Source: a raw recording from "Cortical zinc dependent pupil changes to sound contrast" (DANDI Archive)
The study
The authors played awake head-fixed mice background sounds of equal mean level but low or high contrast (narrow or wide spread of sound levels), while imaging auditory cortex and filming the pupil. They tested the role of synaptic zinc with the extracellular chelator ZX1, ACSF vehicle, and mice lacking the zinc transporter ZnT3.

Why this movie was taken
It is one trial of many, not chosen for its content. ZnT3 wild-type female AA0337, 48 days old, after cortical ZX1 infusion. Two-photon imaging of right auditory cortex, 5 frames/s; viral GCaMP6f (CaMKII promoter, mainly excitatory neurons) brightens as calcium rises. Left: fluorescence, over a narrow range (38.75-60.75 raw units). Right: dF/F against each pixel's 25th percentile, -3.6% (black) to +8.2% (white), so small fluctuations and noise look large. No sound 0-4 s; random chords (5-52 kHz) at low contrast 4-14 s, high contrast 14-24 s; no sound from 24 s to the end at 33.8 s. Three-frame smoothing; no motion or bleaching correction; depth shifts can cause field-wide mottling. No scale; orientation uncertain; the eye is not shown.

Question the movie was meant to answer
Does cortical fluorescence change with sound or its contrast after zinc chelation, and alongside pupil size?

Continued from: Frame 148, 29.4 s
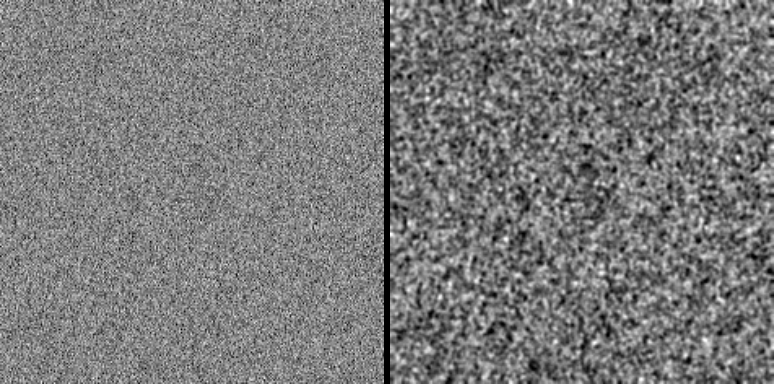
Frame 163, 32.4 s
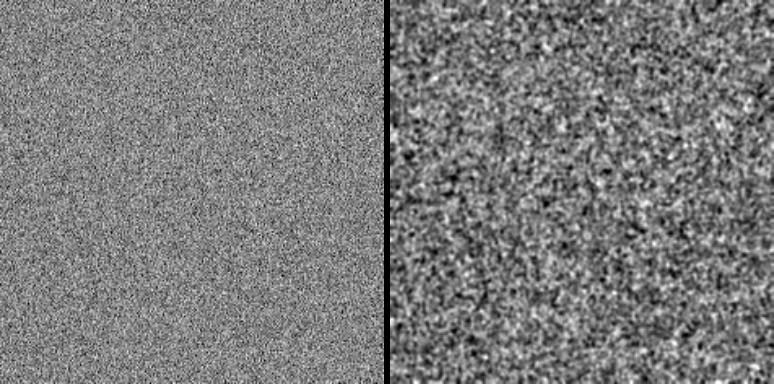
The excitatory neurons remain in post-sound silence, 8.4 s after the chords, with no cell-sized transient. The field-wide signal stays raised but wanders: 0.7% above the pre-sound mean at 29.8 s, 1.0% at 31.0 s, 0.8% at 31.4 s and 1.0% at 32.4 s. Over the same stretch the mouse's arousal probably rises, with the pupil record averaging 140% of its pre-sound radius at 30-32 s. The signal makes no comparable climb, remaining below its level in the seconds after the chords, so this trial gives no sign that arousal drove a shared calcium rise.

The darker central area at 29.4 s is not evident at 30.0 s, and smoothing shares no data between those views, so noise is likelier than a lasting local fall in calcium. A thin bright curve near the field edge at 30.4 s is lost by 30.8 s, and a short oblique streak at 31.4 s is not clear at 30.8 or 32.0 s. A brief dendritic calcium event could look like either, but so could chance alignment of noise. A soft patch at 32.4 s is too new to judge.

Any gain recovery after the sound is probably largely complete, leaving sparse spontaneous spiking that this recording would not show.

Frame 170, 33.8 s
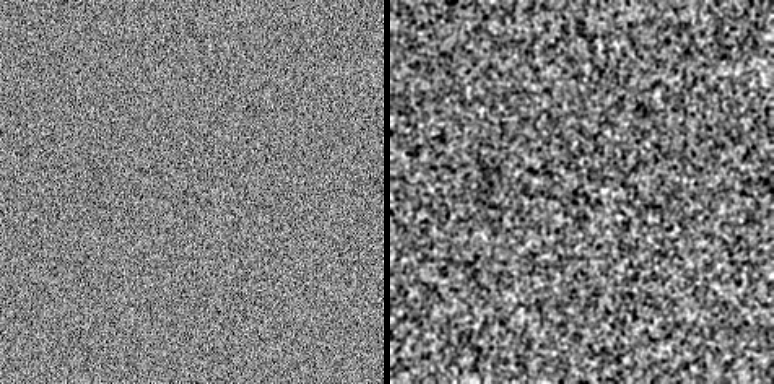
The excitatory neurons end the trial in silence, 9.8 s after the chords, with no cell-sized transient. The pupil record reaches its widest, averaging 167% of its pre-sound radius from 32 s to the end, so the mouse is probably at its most aroused. The field-wide signal does not follow: it stays 0.9-1.0% above its pre-sound mean, below its crest at 27 s. At 33.8 s the dF/F grain coarsens everywhere, with bright and dark extremes growing together. A synchronous burst would brighten the field one way, so this is probably the smoothing running out of frames, mirroring the first frames.

The soft patch at 32.4 s is still there at 32.6 s but lost by 32.8 s, and a compact spot at 32.6 and 32.8 s is gone by 33.2 s, both too brief for a strong GCaMP6f transient. A brighter patch near the field edge at 33.8 s has no later frame to test it.

Across the trial, no sound onset, contrast switch or offset brought a prompt shared response, and the slow rise of the whole field followed neither sound nor pupil closely. Since labelled cells are not visible, this cannot show that they were quiet. Whether zinc shapes contrast adaptation, or its link with pupil size, needs recordings with resolved cells, many trials and vehicle controls.

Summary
In auditory cortex, thalamic and recurrent inputs excite the excitatory neurons, and local inhibition keeps firing sparse. In other work, these neurons lower their gain when sound levels vary widely. Synaptic zinc restrains NMDA receptors, yet chelating it with ZX1 in awake mice lowered the sound responses of excitatory neurons, partly through more responsive inhibitory cells (PMC5876454). ZX1 should have captured that zinc throughout this trial.

No neuron could be followed at any stage: silence (0-4 s), low contrast (4-14 s), high contrast (14-24 s) or silence again (24-33.8 s). Local brightness behaves like smoothed random noise, and even the average of all frames shows no somata, vessels or neuropil texture. The field as a whole did change. It dipped 0.4% below its pre-sound mean at 7.6 s, rose to 0.5% above by 13.2 s, fell and rose again between 14 and 20 s, reached 0.9% at 22.4 s and peaked at 1.3% at 27.0 s, in silence, before settling near 0.9%. Before the sound it ranged over about ±0.25%. The rise was shared evenly across the field, so it could be diffuse calcium signal, stray light or detector drift. Coarser grain at 0.0 and 33.8 s probably reflects smoothing with fewer frames.

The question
Fluorescence changed slowly during the trial, but not promptly with sound or its contrast. Across onset, the switch and offset the field moved by less than 0.2%, no more than at arbitrary moments. The largest rises began within a steady contrast, and the peak came 3 s after the chords ended. Nor did it track the pupil beyond a shared upward trend: the signal sat still or sank at the 18-20 s dilation (131%) and stayed below its peak at the largest one (167% from 32 s). The movie therefore does not settle the question. It gives no sign of a large, synchronous response, but because labelled cells are not visible it cannot establish their silence. One trial cannot show what zinc does. In other trials of this study, with or without ZX1, cells and their transients are plain, so cell-by-cell averages from those, aligned to the pupil, are the way to answer it.

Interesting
1. The excitatory neurons are not recognisable even in the average of the whole trial, although other ZX1-treated mice in this study show bright somata with clear transients. Chelation alone therefore does not explain it. Little expression, a wrong focal plane, a blocked light path or low laser power or detector gain could. I am confident of the absence, not its cause. A structural image of the same site and other trials from this mouse would test it.

2. The whole field brightened by about 1.7% from its lowest point (7.6 s) to its highest (27.0 s), evenly from region to region. A tissue-wide calcium rise is possible, but an even shift without cell or vessel pattern suits stray light or detector drift as well. My confidence that the shift is real is high, and that it is neuronal low. A recording with the laser shuttered, or a look for the same drift in silent trials, would separate these.

3. A soft central patch around 28.0 s, in silence, could be a small spontaneous burst, but patches as strong occur somewhere in about one frame in nine, so chance suffices. My confidence that it is neural is very low. Other trials would show whether an active cell lies there.

